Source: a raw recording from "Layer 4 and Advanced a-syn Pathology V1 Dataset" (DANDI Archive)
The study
Alpha-synuclein preformed fibrils, which seed Lewy-like aggregates, were injected into mouse primary visual cortex (V1), and neuronal calcium was imaged there in vivo months later. The collection follows layer 4 activity at 3-6 months and, in other mice, activity at an advanced stage of pathology.

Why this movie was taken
It is one of many runs, here live Scnn1a-Cre:GCaMP8s mouse 1999, 3 months after injection; whether it received fibrils or was a control is not stated. The run is labelled DG, read as drifting gratings; stimulus times are not stored. Two-photon imaging shows GCaMP8s, targeted mainly to layer 4 excitatory neurons and brighter when they fire; aggregates are not labelled. Left: fluorescence, fixed contrast. Right: same field, rise above each pixel's 30th percentile in this clip, black 0% to white +58%; steady activity is therefore hidden, fine speckle is noise and embossed edges are motion. Imaged at 10 Hz, four raw frames averaged per movie frame (0.4 s); 59.6 s excerpt (raw frames 183-782 of 1500), rigidly aligned and smoothed. No bleaching correction; spatial scale and depth not given; orientation may be rotated or mirrored.

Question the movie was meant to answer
Which labelled cells, if any, change in calcium signal during the run, when and where, and are changes isolated or shared across the field?

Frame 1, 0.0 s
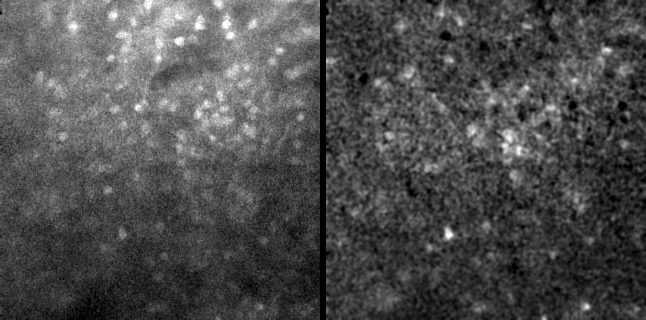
Excitatory neurons of layer 4 in mouse primary visual cortex are being watched as they fire. These cells receive thalamic input, excite one another and pass the visual signal mainly to layer 2/3. Each spike opens voltage-gated calcium channels, and GCaMP8s brightens as it binds the incoming calcium; the signal then fades over a few hundred milliseconds or longer as calcium is pumped out and the sensor releases it, so a bright soma reports recent firing. Drifting gratings should recruit neurons by their preferred orientation, direction and receptive-field position. The wider study asks whether seeded alpha-synuclein disturbs this activity, though this animal's treatment is unknown and aggregates are unlabelled.

The network begins sparsely active. Labelled somata are visible mostly in the upper half of the field, with a dense group right of centre beside a dark gap that is probably a blood vessel or its shadow. At the lower-left edge of that group, a few adjoining cells stand above their own baseline, while an isolated neuron in the dimmer tissue below is more strongly raised, as is a small group at the bottom edge. Most other bright somata show little rise, so their resting brightness probably reflects sensor level or steady calcium. With only one frame, neither onset nor a link to a grating can be established.

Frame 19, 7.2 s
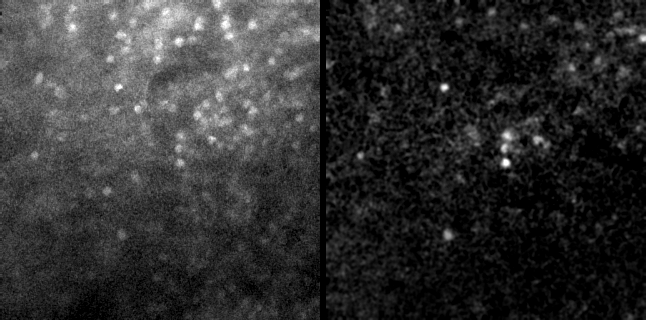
A small set of layer 4 neurons fires on separate schedules, on top of a signal shared by the whole field that surges and dips before it collapses. At the lower-left edge of the dense group, the lowest cell of a short column climbs by about 3.6 s and stays high to 7.2 s. GCaMP8s would normally fade sooner after a single brief burst, so this cell is probably still firing. A neuron left of the vessel-like gap peaks near 4.8 s, dips, then brightens again; another beside the column peaks near 6 s, and a far-left neuron that was high near 4 s has faded by 7.2 s. Such staggering would fit different tuning to gratings, or spontaneous firing.

The shared signal surges at 1.2, 2.4 and 3.2-4.8 s, and the field then loses about 11% of its fluorescence between 6.8 and 7.2 s. The pattern of resting somata does not change across that step, so pooled neuropil activity is likelier than a focus shift; jGCaMP8 sensors are known to give strong neuropil signals in mouse V1 (PMC10060165). The column and the isolated lower neuron remain raised without it, so their signals are not just this shared change.

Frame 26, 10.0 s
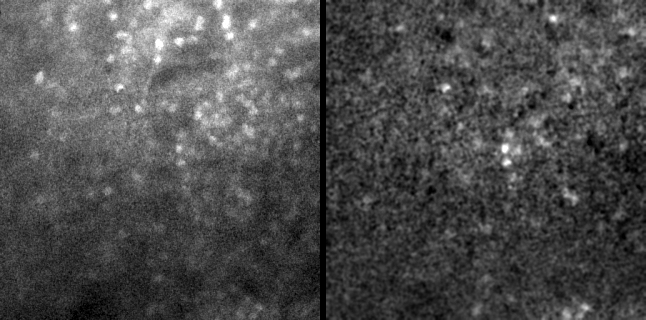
The active set changes over this interval: neurons that were high together fall, and different cells stand out by 10.0 s. The three-cell column is strong until 8.0 s, then weakens by 8.8 s. Its middle cell recovers to become the brightest by 9.6 s, while the lowest cell only partly regains its signal. The isolated lower neuron, raised since the start, fades through 9.2 s and is lost in the background by 10.0 s, as expected if its firing slowed and calcium was cleared. The neuron left of the vessel-like gap fades, then brightens again at 10.0 s, so it probably fires intermittently. A small group at the bottom edge strengthens, and a neuron below the dense group emerges.

The shared signal jumps at 7.6 s, is almost gone by 8.8 s, then climbs again. Resting somata keep the same pattern through the jump and fall, which favours pooled neuropil activity over refocusing; only a slight tissue movement accompanies the rise at 9.6-10.0 s. The column and the isolated neuron also fall relative to their immediate surroundings, so their fading reflects less firing rather than loss of the shared signal alone.

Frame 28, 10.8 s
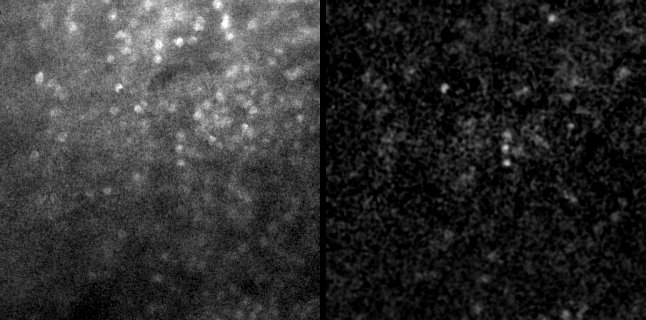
The three-cell column stays active while the rise around it collapses, so its signal does not depend on the shared change. Its middle cell, the brightest at 10.0 s, drops by 10.4 s and is then roughly level with the lowest cell, while the top cell becomes easier to pick out against the darker surroundings. Probably all three are still firing, or clearing calcium slowly; shared input or mutual excitation could keep neighbours raised together, but the movie cannot test either. The neuron left of the vessel-like gap also keeps its own rise, about 30-35% above its surroundings throughout; its apparent dip at 10.4 s is only the shared signal falling. The bottom-edge group holds its rise at 10.4 s and loses much of it by 10.8 s, and the neuron below the dense group weakens too, probably because both slowed their firing.

Most of the field-wide fall occurs within 0.4 s. The resting somata keep the same pattern and simply stand in a dimmer background, which fits pooled neuropil activity dropping; GCaMP8s and calcium in thin processes are fast enough for this.

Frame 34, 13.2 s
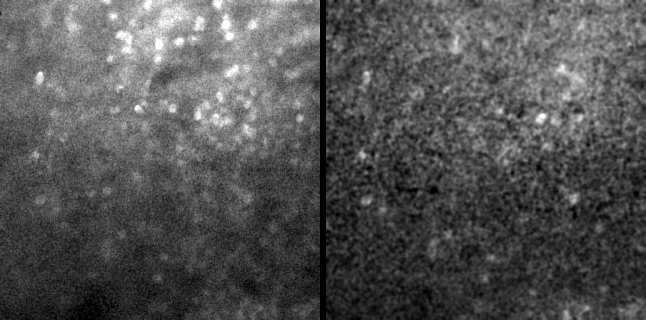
The active set turns over again: the three-cell column loses its signal, and a neuron inside the dense group becomes the strongest responder. The column's top cell fades first, the middle and lowest cells weaken through 12.0 s, and only a diffuse patch remains at 12.4 s. A fade over a second or more is compatible with firing slowing while calcium is cleared. The neuron left of the vessel-like gap drops from about 30% above its surroundings at 11.2 s to near background by 12.0 s. The dense-group neuron rises above its neighbours between 12.8 and 13.2 s, quickly enough for a new burst, while cells at the far left also strengthen.

The shared signal creeps up from about 12.0 s and jumps at 13.2 s. The neuron below the dense group already stands above its surroundings at 12.8 s, before the jump, and the bottom-edge group is raised again at 13.2 s, so both are probably firing rather than merely riding the shared rise. The pattern of resting somata is unchanged across these steps. The column cells sink into their surroundings because they are weakly labelled at rest, not because they leave focus.

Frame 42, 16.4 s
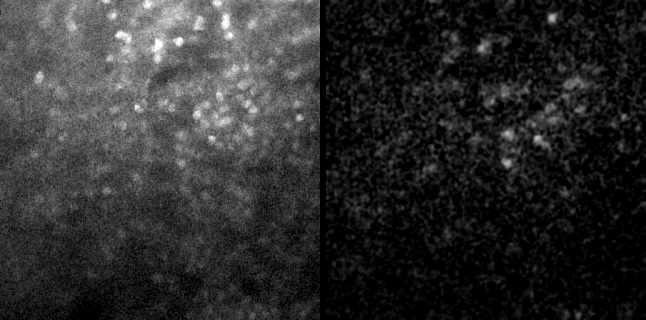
Layer 4 activity passes between individual neurons again, this time with better evidence of independent firing. The dense-group neuron stays bright as the shared signal falls at 13.6-14.4 s, then loses its own rise between 15.2 and 16.0 s as that signal climbs, so its response is not just the common change. A cell just below it builds from 13.6 s and peaks near 15.2 s, and a neuron at the top edge stays raised from about 14.4 s. Such prolonged signals imply repeated spiking.

Other cells are briefer: one left of the vessel-like gap peaks at 15.2 s, and another below it jumps at 15.6 s and is nearly back to its surroundings by 16.4 s. A single burst followed by calcium clearance would give that time course.

As the shared signal collapses at 16.4 s, the column's top and lowest cells and the neuron beside the column rise together within 0.4 s, the last from background to about 30% above its surroundings. They brighten against a falling field, and the pattern of resting somata does not change, so this is probably renewed firing, perhaps through shared input, rather than cells returning to focus.

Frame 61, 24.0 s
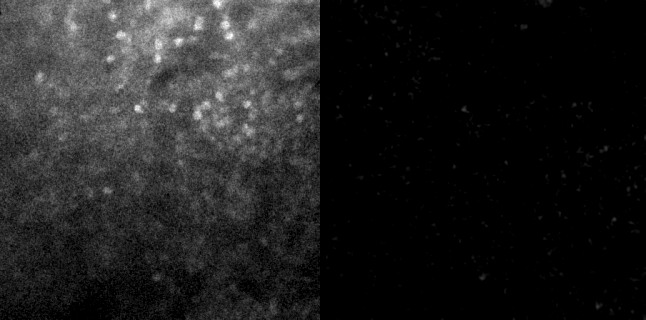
Layer 4 activity thins to a few neurons, and the column's lowest cell gives the clearest case for renewed firing. Its signal has nearly gone by 17.6 s, along with many of the responses seen at 16.4 s, but it is strong at 18.8 s and still detectable at 20.0, 21.6 and 22.8 s. Because it stands out when the surrounding signal is low at 20.0 s and high at 22.8 s, a shared change alone cannot explain it; repeated spiking probably keeps replenishing its calcium. The top-edge neuron remains raised without a clear break until about 20 s, and a neuron at the lower border of the dense group fires from 20.8 to 23.2 s. These separate schedules argue against one network-wide burst.

The shared signal pulses at 18.4, 20.8 and 22.4 s, then almost the whole field falls below baseline by 24.0 s. Resting somata keep their pattern through these steps, so pooled neuropil activity probably ebbed; refocusing is not needed to explain it. Field fluorescence also averaged about 8% lower in the second ten seconds than in the first, through bleaching, slow drift or less activity, which lowers every signal. Even so, weakly active cells could lie below threshold, so this does not show layer 4 fell silent.

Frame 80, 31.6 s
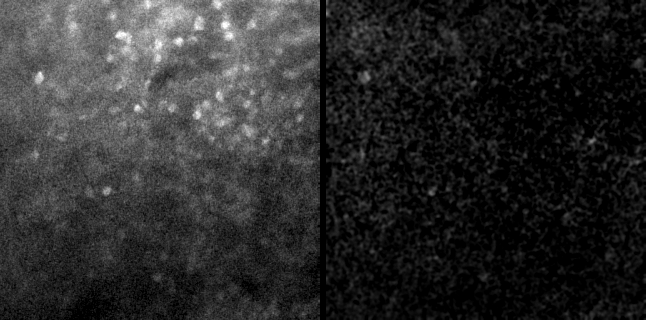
Layer 4 firing stays sparse but passes to new neurons over this interval. A neuron isolated in the dimmer tissue below, a different cell from the one active at the start, builds from about 27 s as an adjacent cell fades. It stands out at 28.0 s when nearly everything else is below threshold, holds about 35% above its surroundings until 30.0 s and is faint by 31.6 s. A plateau of some two seconds probably reflects repeated spiking, followed by calcium clearance. A neuron at the lower right of the dense group, away from the vessel-like gap, emerges at 28.8 s, peaks at 30.0 s, then weakens.

Others follow separate schedules: an upper neuron near the gap is raised from 29.2 to 30.0 s, a cell at the gap's left end is briefly raised near 30.0 s, and the far-left neuron brightens from 30.8 s. Differing grating preferences or spontaneous activity could explain this.

The shared signal rises by 25.6-26.8 s, collapses by 28.0 s and returns by 29.2 s. The isolated neuron's own rise stays level across that swing, so it cannot be a by-product of the shared change.

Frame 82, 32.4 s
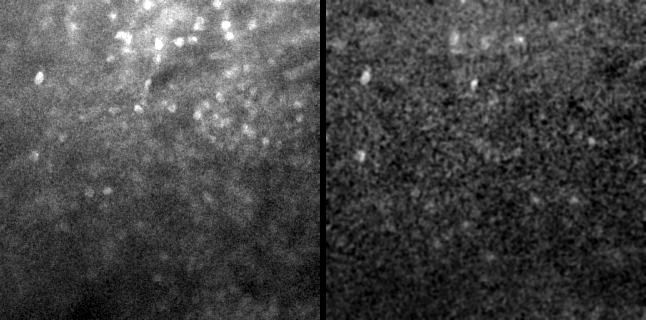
Several scattered layer 4 neurons strengthen within 0.8 s while the whole field rises with them. The far-left neuron, already climbing at 31.6 s, reaches about 34% above its surroundings by 32.0 s and stays high. A cell at the left end of the vessel-like gap, distinct from the neuron farther left that fired earlier, doubles its rise by 32.0 s, and a second far-left cell, lower down, builds more gradually. Onsets this fast fit new spike bursts, perhaps a shared visual drive or a change in brain state, though no grating onset can be assigned. The neuron at the lower right of the dense group keeps a modest steady rise, and the isolated lower neuron fades into the background, so not every cell follows the same course.

The field gains about 6% of baseline from 31.6 to 32.0 s and a further 5% by 32.4 s, evenly from side to side. The vessel-like gap seems to change outline because the neuron at its end brightens; the pattern of resting somata otherwise holds, so pooled neuropil activity is likelier than refocusing. The neurons named as rising do so beyond this shared change.

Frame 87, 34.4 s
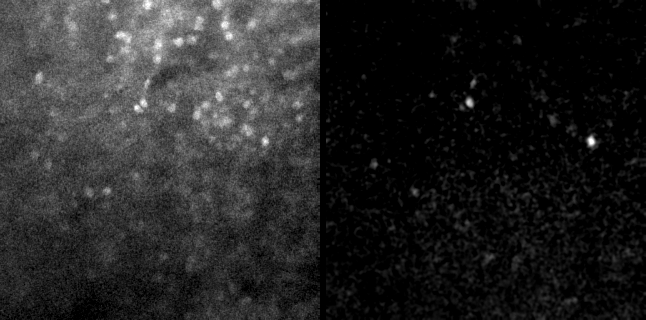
Layer 4 firing hands over from the far-left neurons to cells beside the vessel-like gap and at the lower right of the dense group. The upper far-left neuron fades over about a second and is back near baseline by 34.0 s, although its soma remains visible and the surrounding signal is high at 33.6 s; calcium clearance after firing slowed explains this.

The lower-right neuron climbs from 32.8 s, is very strong by 33.6 s and holds to 34.4 s. The neuron at the gap's left end strengthens by 33.6 s. The one just below it, moderately raised at 33.2 s, joins within 0.4 s and stays bright after its neighbour drops by about half at 34.4 s. Shared tuning or input could align their onsets, but they do not stop together. A dense-group neuron jumps at 34.0 s and is already fading at 34.4 s.

Both persistent responders outlast the field-wide collapse at 34.4 s, pointing to real repeated spiking. Because one gap cell falls while the other beside it does not, and resting somata keep their pattern, the fall is probably that neuron's own calcium clearing.

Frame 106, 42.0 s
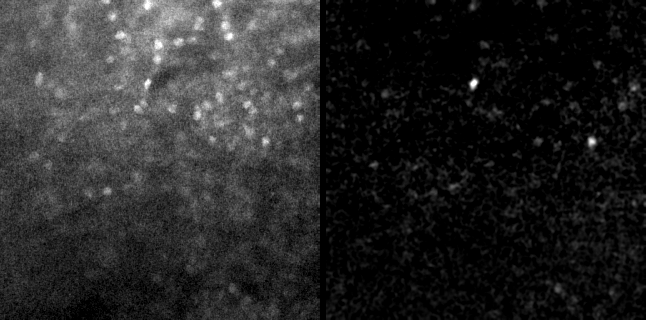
Layer 4 firing concentrates in two distant neurons that fire, quieten and fire again: the cell at the left end of the vessel-like gap and the one at the lower right of the dense group. Both are very strong at 36.8 s and well down by 38.4 s. The gap neuron partly recovers from 38.8 s and is strong again by 40.8 s, whereas the lower-right cell stays weak at 39.6 s and is still climbing at 41.6 s. Repeated bursts separated by calcium clearance would explain this. Their similar timing could reflect shared tuning or visual drive, but stimulus times are missing.

The cell just below the gap neuron fades by 35.6 s, partly recovers at 36.4-36.8 s, then drops out while its neighbour fires again, so proximity alone does not set their timing. The neuron farther left of the gap, active early on, and one below it fire briefly at 38.4-39.2 s.

The shared signal also peaks at 36.8 and 40.8 s, but both neurons keep most of their rise when it vanishes at 37.2 s and again as it subsides at 42.0 s, supporting their own spiking. Two upper-field cells are raised from 36.0 to about 37.2 s, and a far-left cell peaks at 40.8 s and remains above its surroundings to 42.0 s, so these too are probably brief bursts.

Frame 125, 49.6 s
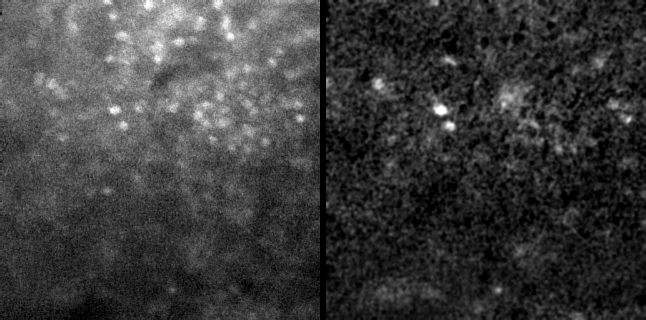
The gap neuron and the lower-right neuron sustain their firing for several seconds before activity passes to a close pair of cells lower and farther from the gap. The gap neuron falls by about half between 42.0 and 43.2 s while the lower-right neuron changes little, so that dip is its own rather than a shared one. Both then reach their highest levels by 44.8 s, as the shared signal collapses, and stand out through the low background at 47.2 s, so repeated spiking probably keeps renewing their calcium. The cell just below the gap neuron is raised from 45.6 to 48.0 s, then drops out while its neighbour stays bright. Cells near the right edge fire at 44.0-46.0 s.

The lower cell of the new pair appears strongly at 48.4 s and is weaker but still raised at 49.6 s, when the upper cell becomes the brightest responder. Their staggered onsets suggest separate spike bursts. The lower-right neuron fades from about 47.6 s, and the gap neuron declines steadily from 48.4 to 49.6 s, as expected of slowing fire.

From 47.6 s the pattern of resting somata changes more than anywhere else in the movie so far: the far-left soma dims as an adjacent one appears. Here the tissue probably did shift in depth, so the pair's sharp onsets and the diffuse patch at the dense group's edge may be partly optical.

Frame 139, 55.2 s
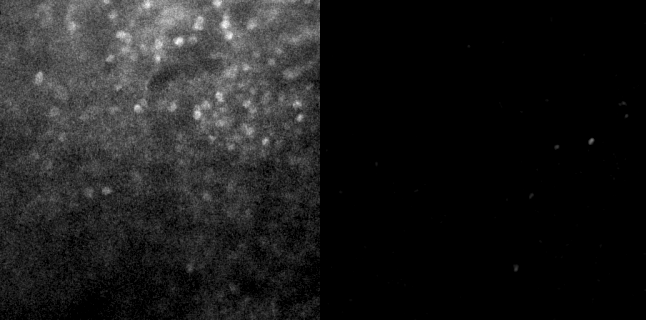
Layer 4 firing passes from the close pair to several other neurons, each on its own schedule. The pair's lower cell is lost by 52.0 s, whereas its upper cell weakens but remains raised until about 54 s, so they probably stopped spiking at different times. The neuron in the dimmer tissue below them that fired at 28-30 s emerges again at 51.2 s, even as the shared signal falls, and fades by 54.4 s, when its neighbour becomes the stronger. Of two adjoining far-left cells, one peaks sharply at 52.4 s and the other, weaker, overtakes it at 53.2 s. Staggered neighbours fit separate tuning or spontaneous bursts better than one common input.

The dense group's lower-border and lower-right neurons stay raised to 55.2 s, probably through repeated spiking. The diffuse patch at its edge breaks into soma-sized spots at 50.4 s and the resting somata regain their usual pattern by about 51 s, so the depth shift has largely reversed; the pair's upper cell stays raised after it, which supports real firing.

The gap neuron's soma is visible from 51.6 s without a rise, so it did slow firing. The near-total fall at 55.2 s is equal across the field and leaves the pattern of somata unchanged, so pooled neuropil activity probably dropped; it need not mean every cell was silent.

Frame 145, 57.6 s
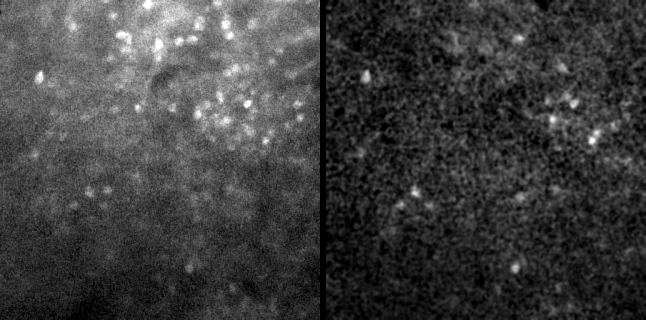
Layer 4 activity recovers from the near-total low at 55.2 s, first in two widely separated neurons and then in more cells. The lower-right neuron of the dense group brightens by 56.0 s and stays raised. The shared signal is still low at its onset, so this is probably renewed spiking. An adjoining cell joins it at 56.8 s and is clear by 57.2 s, perhaps through shared input or mutual excitation.

A far-left neuron jumps at 56.0 s and stays about 30-40% above its surroundings; its slight dip at 56.4 s follows the background on that side. Two dense-group neurons follow, one building from 57.2 s and the other strong at 57.6 s, while cells in the dimmer tissue below also strengthen.

The shared rise begins on the dense-group side, where at 56.8 s the field is about 12% above baseline against 4% on the far side, and evens out by 57.6 s. Neither refocusing nor a change in illumination would readily start on one side while the resting somata keep their pattern, so regional neuropil activity that then spreads is the better reading.

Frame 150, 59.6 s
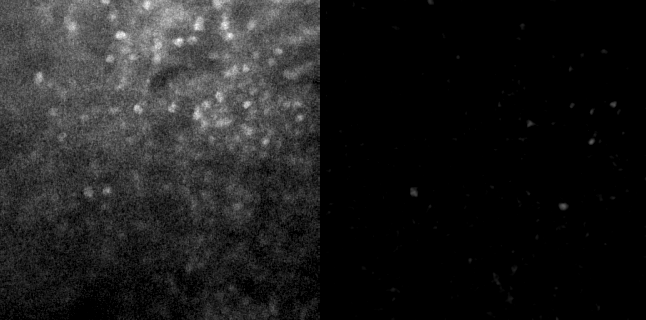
Layer 4 firing thins again as the excerpt ends, with neurons dropping out one by one rather than together. The adjoining cell beside the dense group's lower-right neuron loses most of its signal by 58.4 s and the two dense-group responders by 58.8 s, while the lower-right neuron stays strong to 58.8 s and is only faint by 59.2 s. The far-left neuron fades over about a second but keeps a visible soma, as expected of calcium clearance after firing slows. A neuron in the dimmer tissue on that side does the opposite, strengthening to 58.8 s and remaining raised at 59.6 s, so it probably keeps spiking. Another dim-tissue neuron, below the dense group, emerges at 58.4-58.8 s and persists.

The shared signal falls in two steps after 58.8 s, the last taking about 12% of field fluorescence in 0.4 s and reaching every region alike. Slight tissue movement accompanies these frames, but across the excerpt such swings come without a change in which somata are sharp, so pooled neuropil activity is the likelier source. The firing best supported is sparse and individually timed.

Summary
Layer 4 excitatory neurons receive visual input from the thalamus, excite one another and relay the signal mainly to layer 2/3. Spiking admits calcium, which GCaMP8s reports before the calcium is cleared, so signals lasting seconds probably reflect repeated firing. In this movie activity was sparse and kept changing hands. A short column beside the dense group dominated until about 10.8 s, with an isolated lower neuron raised for the first 9 s, followed by a dense-group neuron at 13.2 s. Activity thinned by 24.0 s, and another isolated neuron in the dimmer tissue was raised at about 27-30 s. Far-left neurons rose at 32.0 s. The gap neuron and the dense group's lower-right neuron were raised repeatedly from about 33 to 47 s, then a close pair from 48.4 s. The lower-right neuron returned at 56.0 s, and at 59.6 s only a few cells remained raised. Field-wide swings, often of 10-15% within 0.4 s, scaled with resting brightness and left the pattern of sharp somata unchanged, so they were probably mostly pooled neuropil activity, which jGCaMP8 sensors report strongly (PMC10060165). A real depth shift occurred mainly at about 47.6-50.4 s, alongside a slow drift through the minute.

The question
The movie answers this largely. Individual neurons do change, mostly singly or in small local sets. The best-supported responses separate from the shared signal: the column at 10.8 s, the isolated neuron at 28.0 s, the gap and lower-right neurons at 37.2, 42.0 and 44.8 s, and the lower-right neuron's rise at 56.0 s. Two dim-tissue neurons also remain raised through the near-total low at 59.6 s. Shared changes across the field are also clear. Neuropil activity in mouse V1 is known to be coherent over at least 200 micrometres (PMC5519560), and at 56.4-57.2 s the rise here began on one side and spread. A fluctuation in illumination cannot be fully excluded for the uniform swings. They showed no regular rhythm, and similar swings occur in a spontaneous-activity run from another mouse, so nothing ties them to gratings. The close pair's onset at 48.4-49.6 s is less secure because the tissue shifted then. Without stimulus times, treatment or aggregate labelling, the movie cannot show grating tuning or an effect of pathology.

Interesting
1. The far-left neuron is prominent at 13.2, 31.6 and 59.6 s, but indistinct at 0.0 and 49.6 s, when an adjacent soma shows instead. The tissue may have returned briefly towards its starting depth, perhaps with locomotion or arousal. I am fairly confident of a depth change at 47.6-50.4 s, but its cause is a guess. Volumetric imaging with a calcium-insensitive red label, plus running and pupil records, would test it.

2. The gap and lower-right neurons, far apart, both peak at 36.8 s, weaken, recover by 42.0 s and peak again at 44.8 s. They could share tuning or a brain-state input. The peaks survive when the shared signal collapses, but the gap neuron also dips alone at 42.4-43.2 s, so confidence is low to moderate. Repeated gratings with known timing, after motion and neuropil correction, would test it.

3. Neighbours sometimes take turns: the close pair fades at different times, and of two far-left cells one leads at 52.4 s and the other at 53.2 s. Adjacent cells may have different tuning, since orientation preferences in mouse V1 are intermixed with only weak clustering (PMC5078743). Confidence is moderate to low from so few events. Tuning curves from stabilised recordings would test it.

